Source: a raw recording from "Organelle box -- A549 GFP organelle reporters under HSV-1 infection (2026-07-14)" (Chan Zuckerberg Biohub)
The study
Live A549 human lung adenocarcinoma cells, each well carrying one GFP-tagged organelle marker, were left uninfected or infected with mCherry-tagged herpes simplex virus 1 (HSV-1) at MOI 3 and imaged by spinning-disk confocal every 3 h.

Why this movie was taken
It is one uninfected control field of many (18 control and 32 infected fields for this marker), collected for comparison with infected wells; nobody chose it for what it shows. Four panels: top left, GFP marker, maximum projection that may not span the whole cell depth; top right, label-free phase, one plane; bottom left, virus mCherry channel, one plane; bottom right, Hoechst (DNA), one plane. The archive names the marker EDC4 (P-bodies), but this is doubtful: the pattern matches ATG101 (autophagosome formation sites) on other plates, so lines may have been swapped. Seven frames, 0 to 18 h after virus was added to the infected wells; 0.351 µm per pixel. Fluorescence is shown at gamma 0.7 with fixed contrast; the brightest parts can saturate. Bleaching, drift and focus are uncorrected. Cells can move, divide or detach unseen between frames.

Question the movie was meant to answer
Without virus, how do the GFP marker's pattern, the cells and their nuclei look over 18 h, and do they change?

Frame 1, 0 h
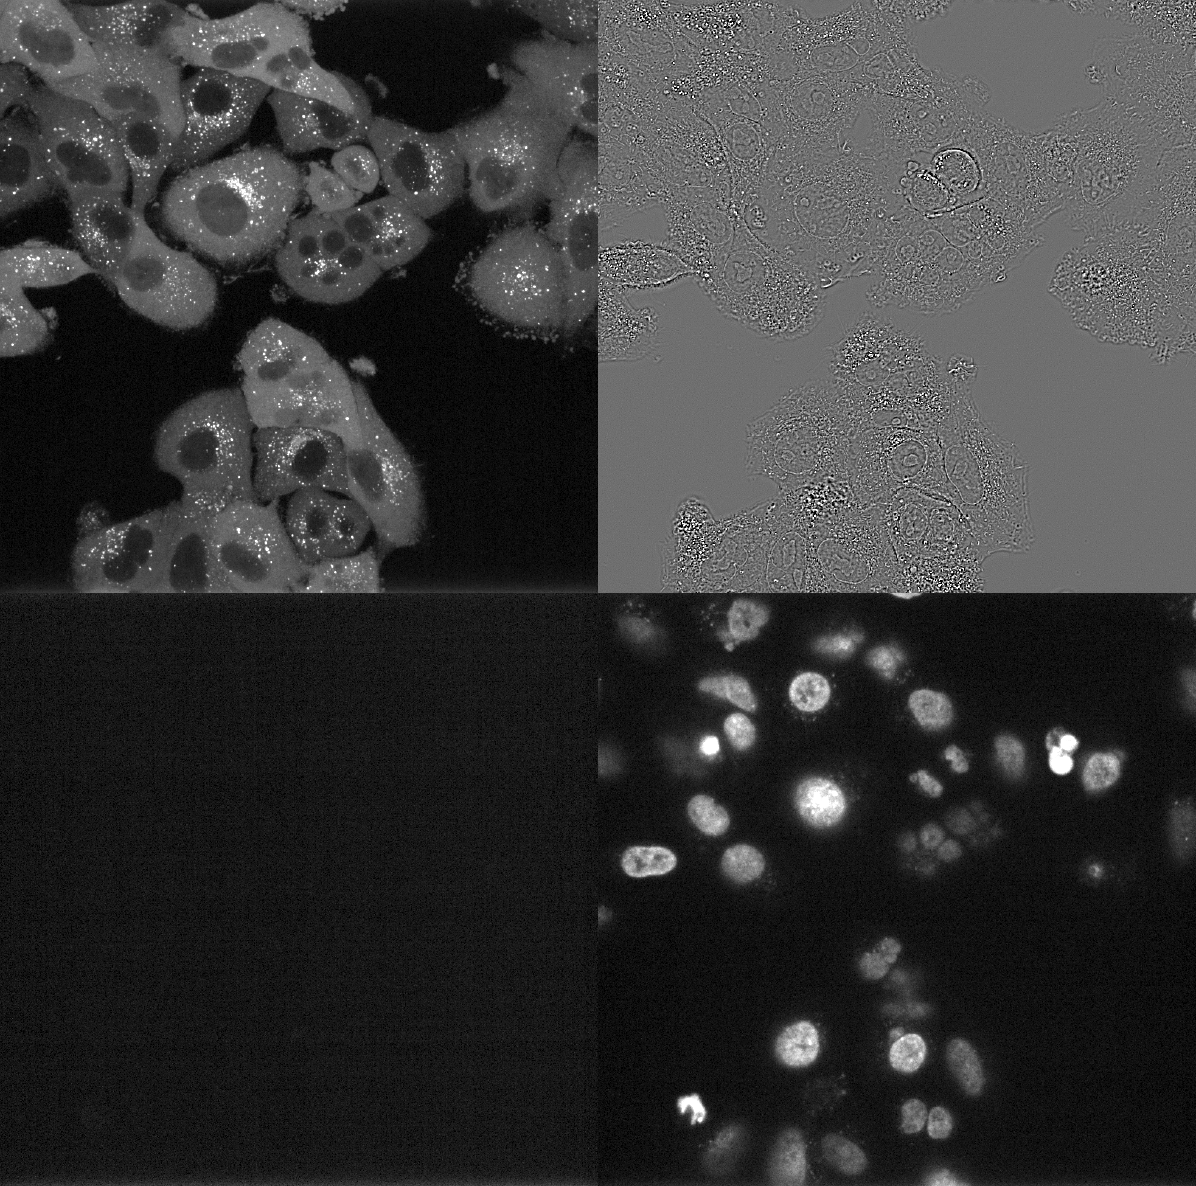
These are A549 lung epithelial cells growing as flat, adherent islands with bare substrate between them, where cells can still spread, migrate and divide. The GFP-tagged protein is partly soluble in the cytosol, largely kept out of the nuclei, and partly gathered into puncta. If it is EDC4, the puncta are P-bodies, condensates that hold translationally repressed mRNA and decapping enzymes. If it is ATG101, they are sites where the ULK1 complex starts autophagosomes. In many cells the puncta crowd beside the nucleus rather than scattering evenly, which hints at membrane-associated structures but cannot settle the identity. Either assembly would respond to stress or nutrients, so this uninfected field tests how much they vary without HSV-1.

At 0 h the virus mCherry channel shows no cellular signal, as expected. The cells are already heterogeneous: puncta number and diffuse GFP differ between neighbours, and although most nuclei are smooth ovals with textured chromatin, some are lobed. Two adjoining flat cells are abnormal: one is multinucleate, with about five small nuclei, and the other has a larger nucleus with several fragments beside it. Both states probably come from earlier failed mitoses. Two small rounded cells next to them could be recent daughters or poorly attached cells. A few very bright, compact DNA bodies look pyknotic, so some death predates the time course.

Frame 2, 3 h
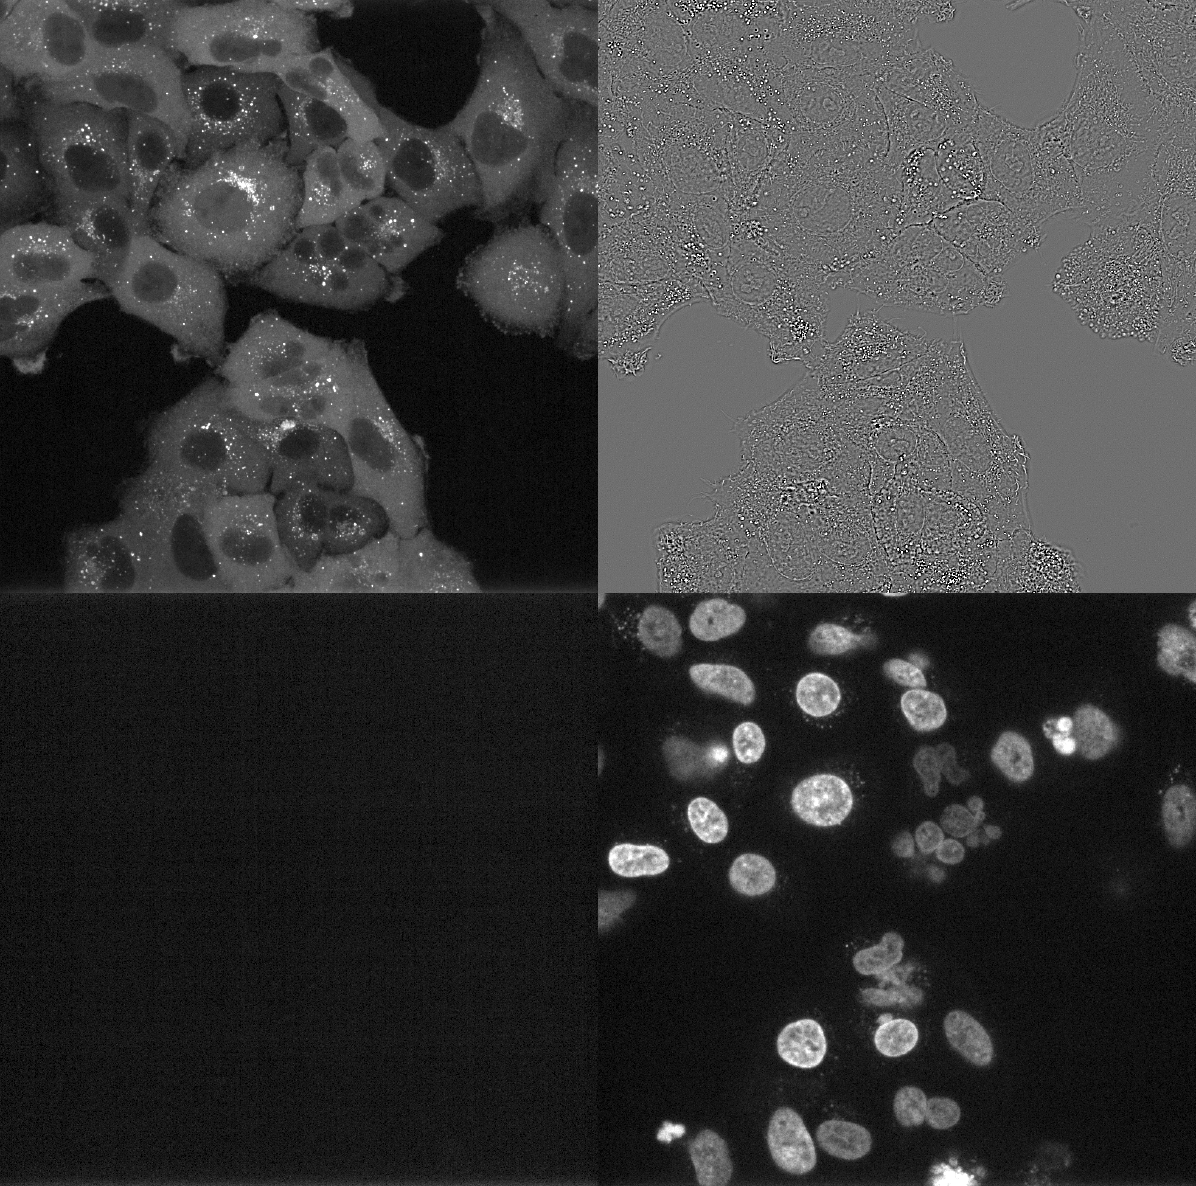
The cells spread while the GFP puncta become sparser across the field. Covered area rises from about 61 to 69%, and the lower island reaches the upper one, probably through actin-driven protrusion. Detected puncta fall from about 46 to 31 per 1000 µm² of cell, and their total also falls although covered area rises, so spreading alone does not explain it. Recovery from stress before the first frame is a possible cause for either candidate marker, but a change in the imaged depth or bleaching could contribute. The remaining spots are no blurrier. Diffuse GFP weakens as cells cover more area, as thinning would do.

The two small rounded cells have flattened and joined the epithelial sheet. Their compact nuclei have become larger, dimmer and lobed, as expected if chromatin decondensed and nuclei grew after mitosis. This favours recent daughters over dying cells, although the division itself was not seen. Both carry puncta beside their nuclei. The multinucleate cell stays attached with its nuclei still separate, and the largest cell keeps its crowded perinuclear puncta.

In one lower-island cell, a large GFP body has brightened beside a small DNA body at the nuclear edge, possibly a micronucleus. Most nuclei look crisper, but a focus change could explain that. Pyknotic bodies persist, and virus mCherry remains absent.

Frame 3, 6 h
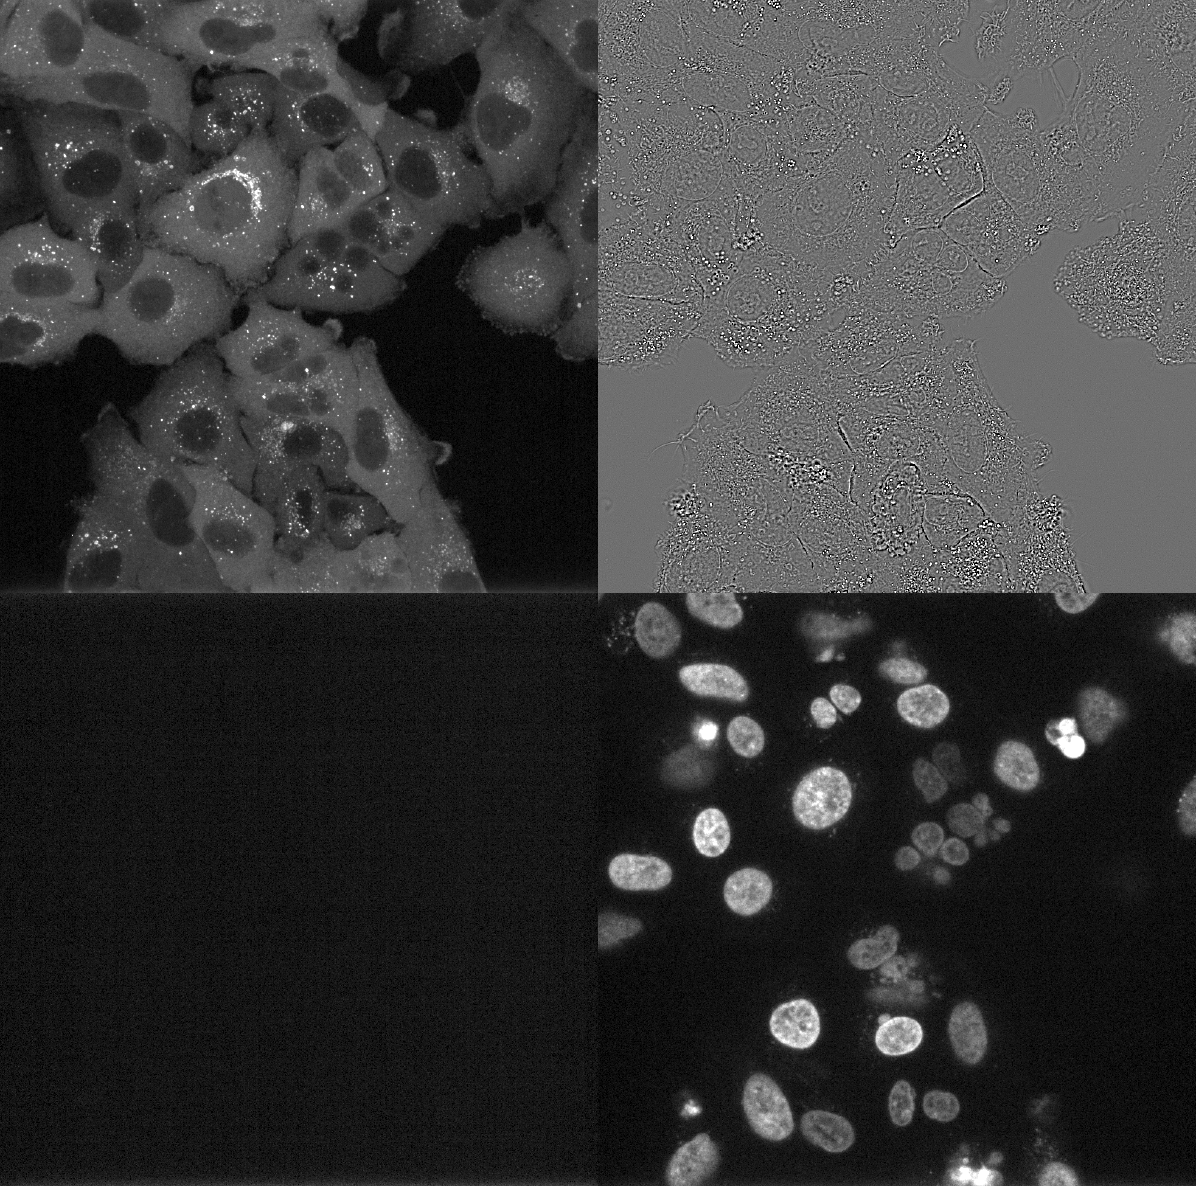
One A549 cell has probably gone through mitosis between frames: the cell above the largest one had a single round nucleus at 3 h, and now two small nuclei lie side by side in its place. Each is much smaller than the original, as expected of newly re-formed daughter nuclei. Its GFP puncta persist, but whether cytokinesis finished is unclear. The earlier pair beside the multinucleate cell now has smoother, less lobed nuclei, continuing the recovery expected after mitosis, while the multinucleate cell remains stable.

In the largest cell, the perinuclear puncta have spread from a cluster into a crescent hugging the nucleus. This suggests organisation by perinuclear membranes or microtubules, which fits ATG101 somewhat better than freely scattered P-bodies, without proving it. Few other cells change their pattern, so this looks like a single-cell difference.

The islands now share a broader contact, and cells are moving into the upper gap. Pyknotic bodies persist, and virus mCherry is still absent.

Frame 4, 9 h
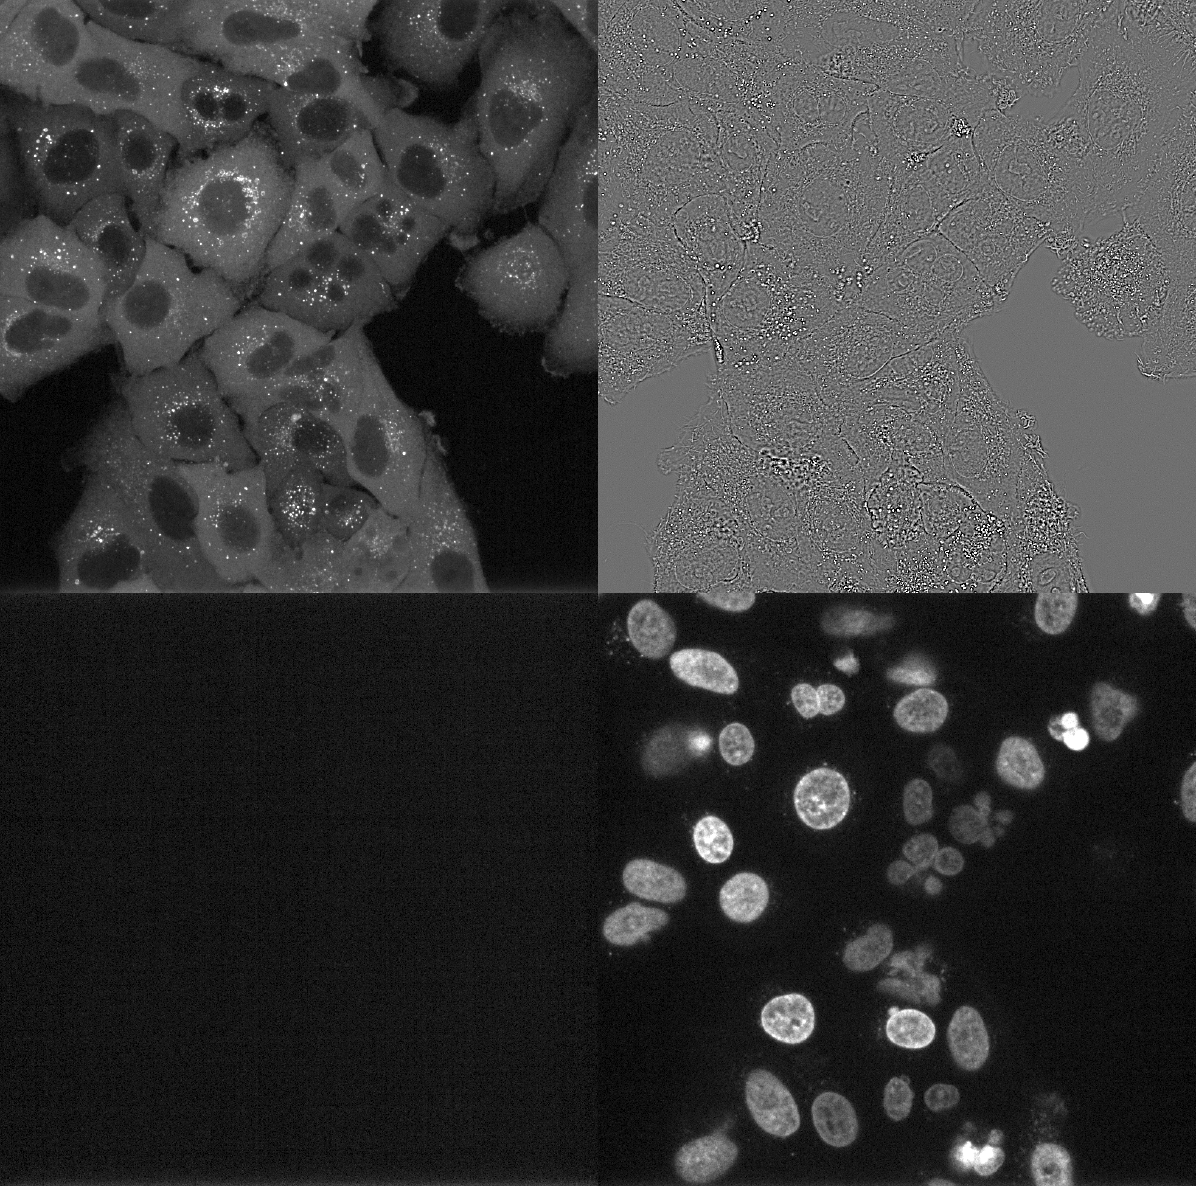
The probable post-mitotic cell above the largest one now looks binucleate, so cytokinesis probably failed or regressed. Its two nuclei have come together until they touch, and GFP puncta surround them in a single, flatter cytoplasm with no visible boundary between them. A membrane lying out of view cannot be fully excluded. The nuclei of the earlier pair beside the multinucleate cell have instead moved apart, as migrating daughters might. The multinucleate cell stays attached and still carries its puncta.

In the largest cell, the dense perinuclear crescent has loosened into more separate puncta around the nucleus. That accumulation was therefore partly reversible, and neither candidate marker is excluded. A small cell in the lower island changes the opposite way, now showing more puncta around and over its nucleus, so assembly and dispersal are not synchronised across the field.

Neighbouring cells broaden the bridge between the islands, probably through continued actin-driven spreading. Pyknotic DNA persists, and virus mCherry remains absent.

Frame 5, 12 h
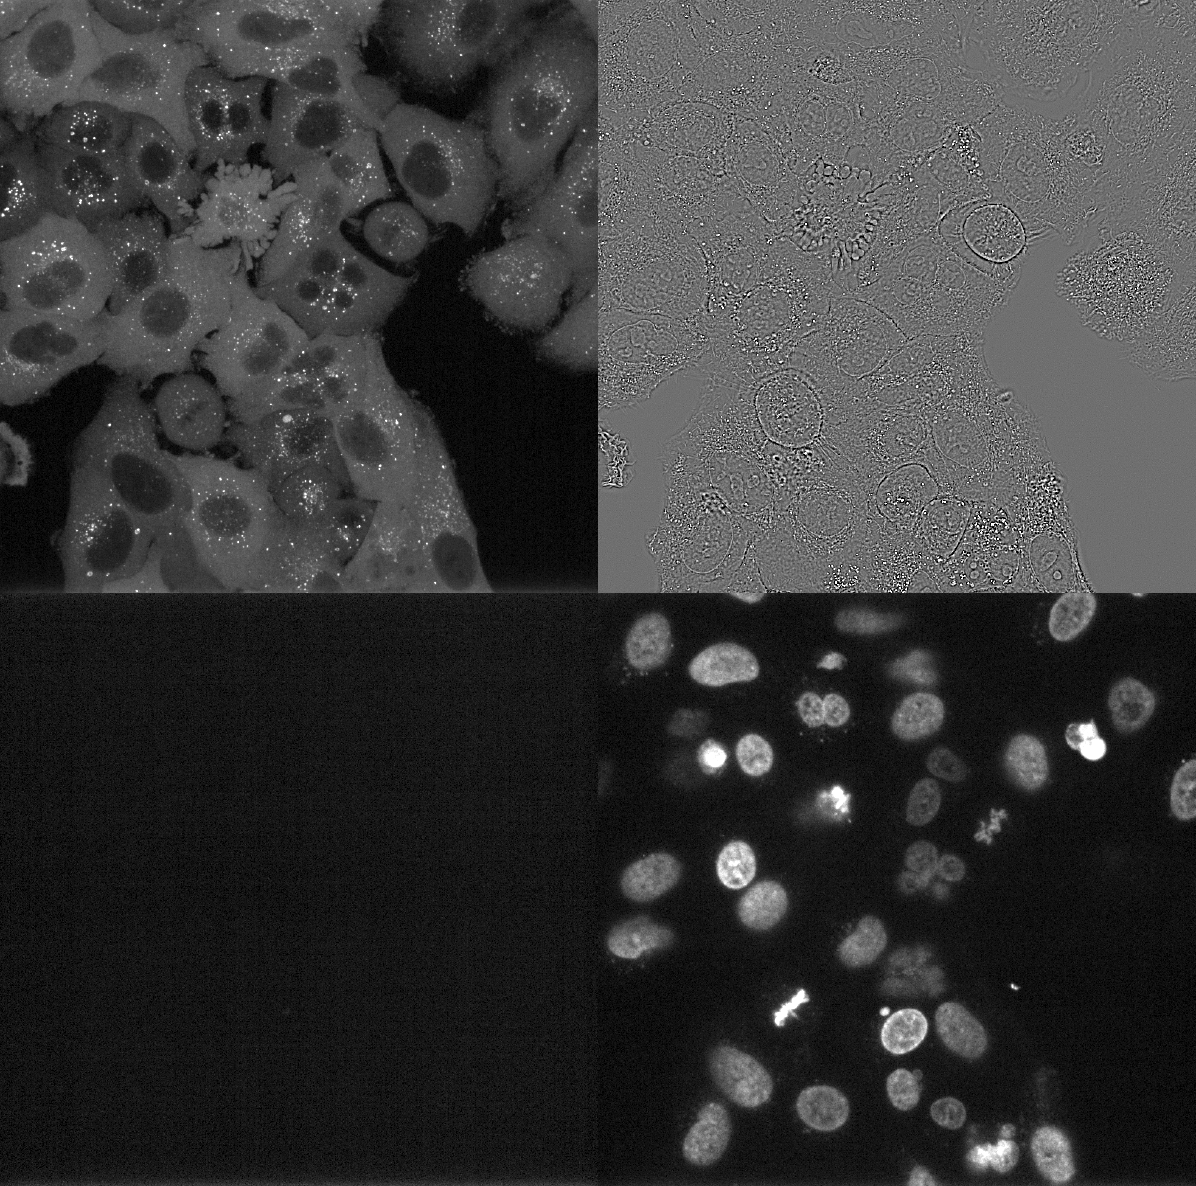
Mitosis dominates this interval in the uninfected A549 cells. In the lower island, one cell has rounded up and aligned its condensed chromosomes into a metaphase plate. The cell with the lobed, fragmented nucleus, beside the still-stable multinucleate cell, has also entered mitosis: it is round, with irregularly arranged condensed chromosomes, so abnormal nuclear shape did not block entry. In both, diffuse GFP now fills the former nuclear area, as expected after nuclear-envelope breakdown, and bright puncta are fewer; in the metaphase cell they are reduced by at least half. In other work P-bodies disassemble in mitosis (PMC3534667) and autophagosome synthesis is repressed (PMC7138195), so this does not identify the marker.

A cell on the far side of the largest one has completed division between frames: its single large nucleus has become two smaller ones, with a visible boundary between two cells. Bright puncta already crowd around and over both daughter nuclei, so assembly recovers soon after mitosis.

The largest cell has probably entered mitosis too. Its chromatin is clumped and bright, diffuse GFP has filled most of the nuclear area, and only scattered puncta remain of the perinuclear accumulation. It has retracted into large surface blebs, which a dividing cell can form when its cortex contracts. Its stage cannot be read, and apoptosis or mitotic catastrophe cannot be excluded from one frame. Virus mCherry remains absent, so HSV-1 is not needed for these changes.

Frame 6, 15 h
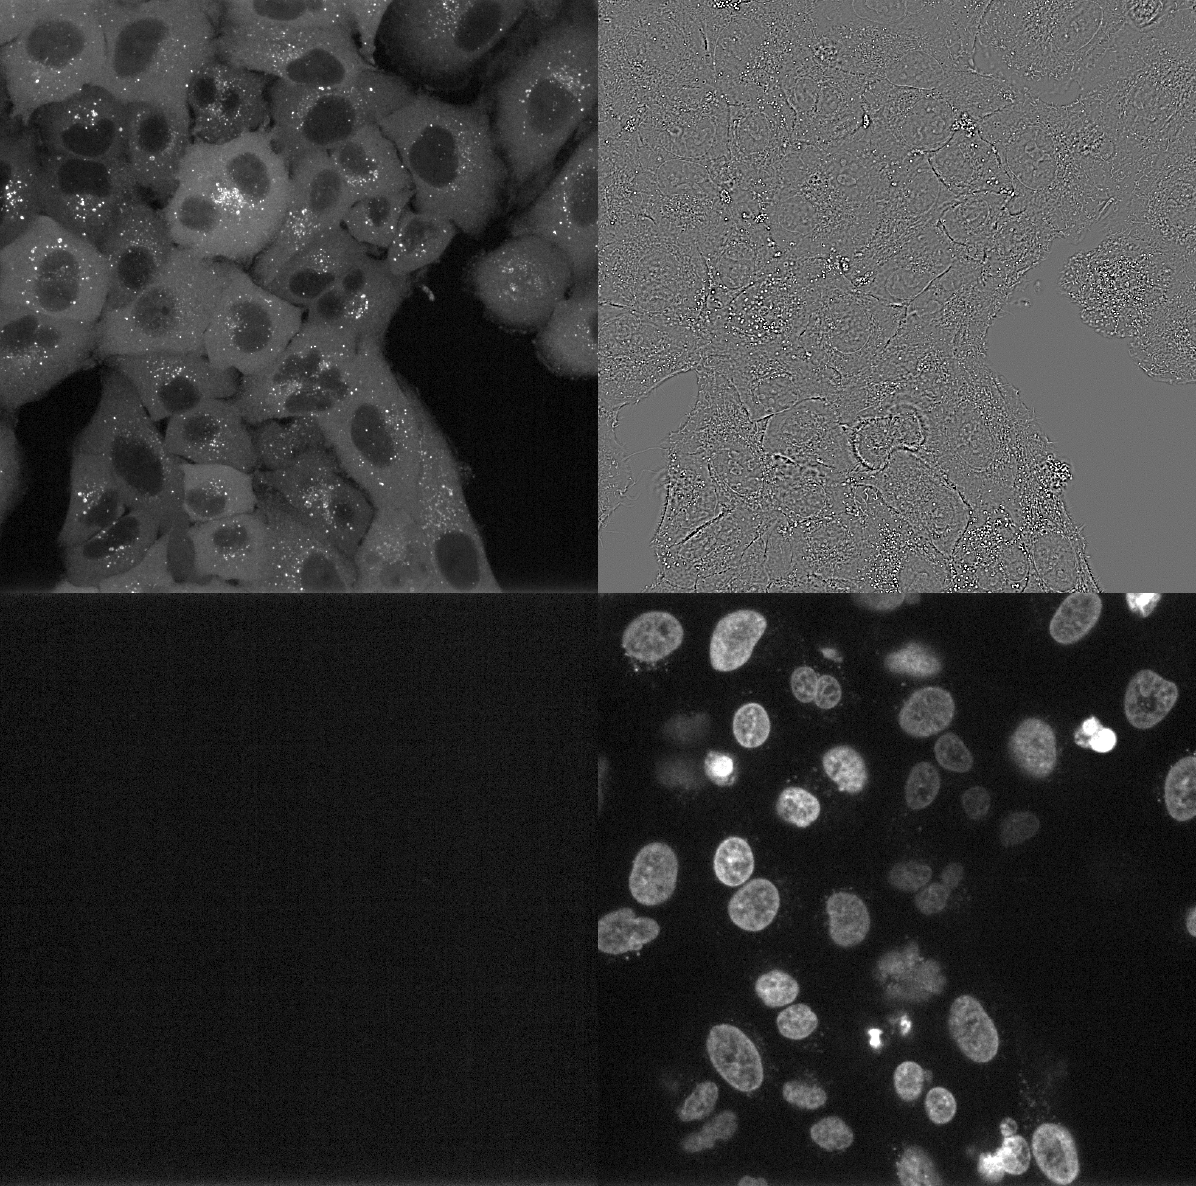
Cell division dominates this interval. The largest cell has left its blebbing, condensed-chromatin state and flattened again with two nuclei, which supports mitosis over death. No boundary is visible between the nuclei, so cytokinesis may have failed or be unfinished. Its puncta have returned as a dense cluster between the nuclei, where daughter centrosomes and Golgi could gather. This fits membrane-associated ATG101 somewhat better than P-bodies, without settling it.

The multinucleate cell has almost certainly divided between frames. A new boundary crosses its former territory, with one elongated nucleus on one side, two smaller nuclei on the other, and a separate puncta cluster in each cell. Four visible nuclei have become three, so their chromosomes were probably mixed in a shared mitosis and repackaged unequally. The metaphase cell has given two separate daughters, and the cell with the fragmented nucleus has divided into two small cells with puncta, so its abnormal nucleus blocked neither entry nor exit.

The lower-island cell with the small DNA body beside its nucleus, still in interphase at 12 h, is now in anaphase or telophase, its DNA in two compact masses and its outline pinched. Its large GFP body is not visible. Two more lower-island cells, one at the left gap and one with bright diffuse GFP, have each become two cells separated by boundaries.

Puncta return after mitosis, and mCherry remains absent.

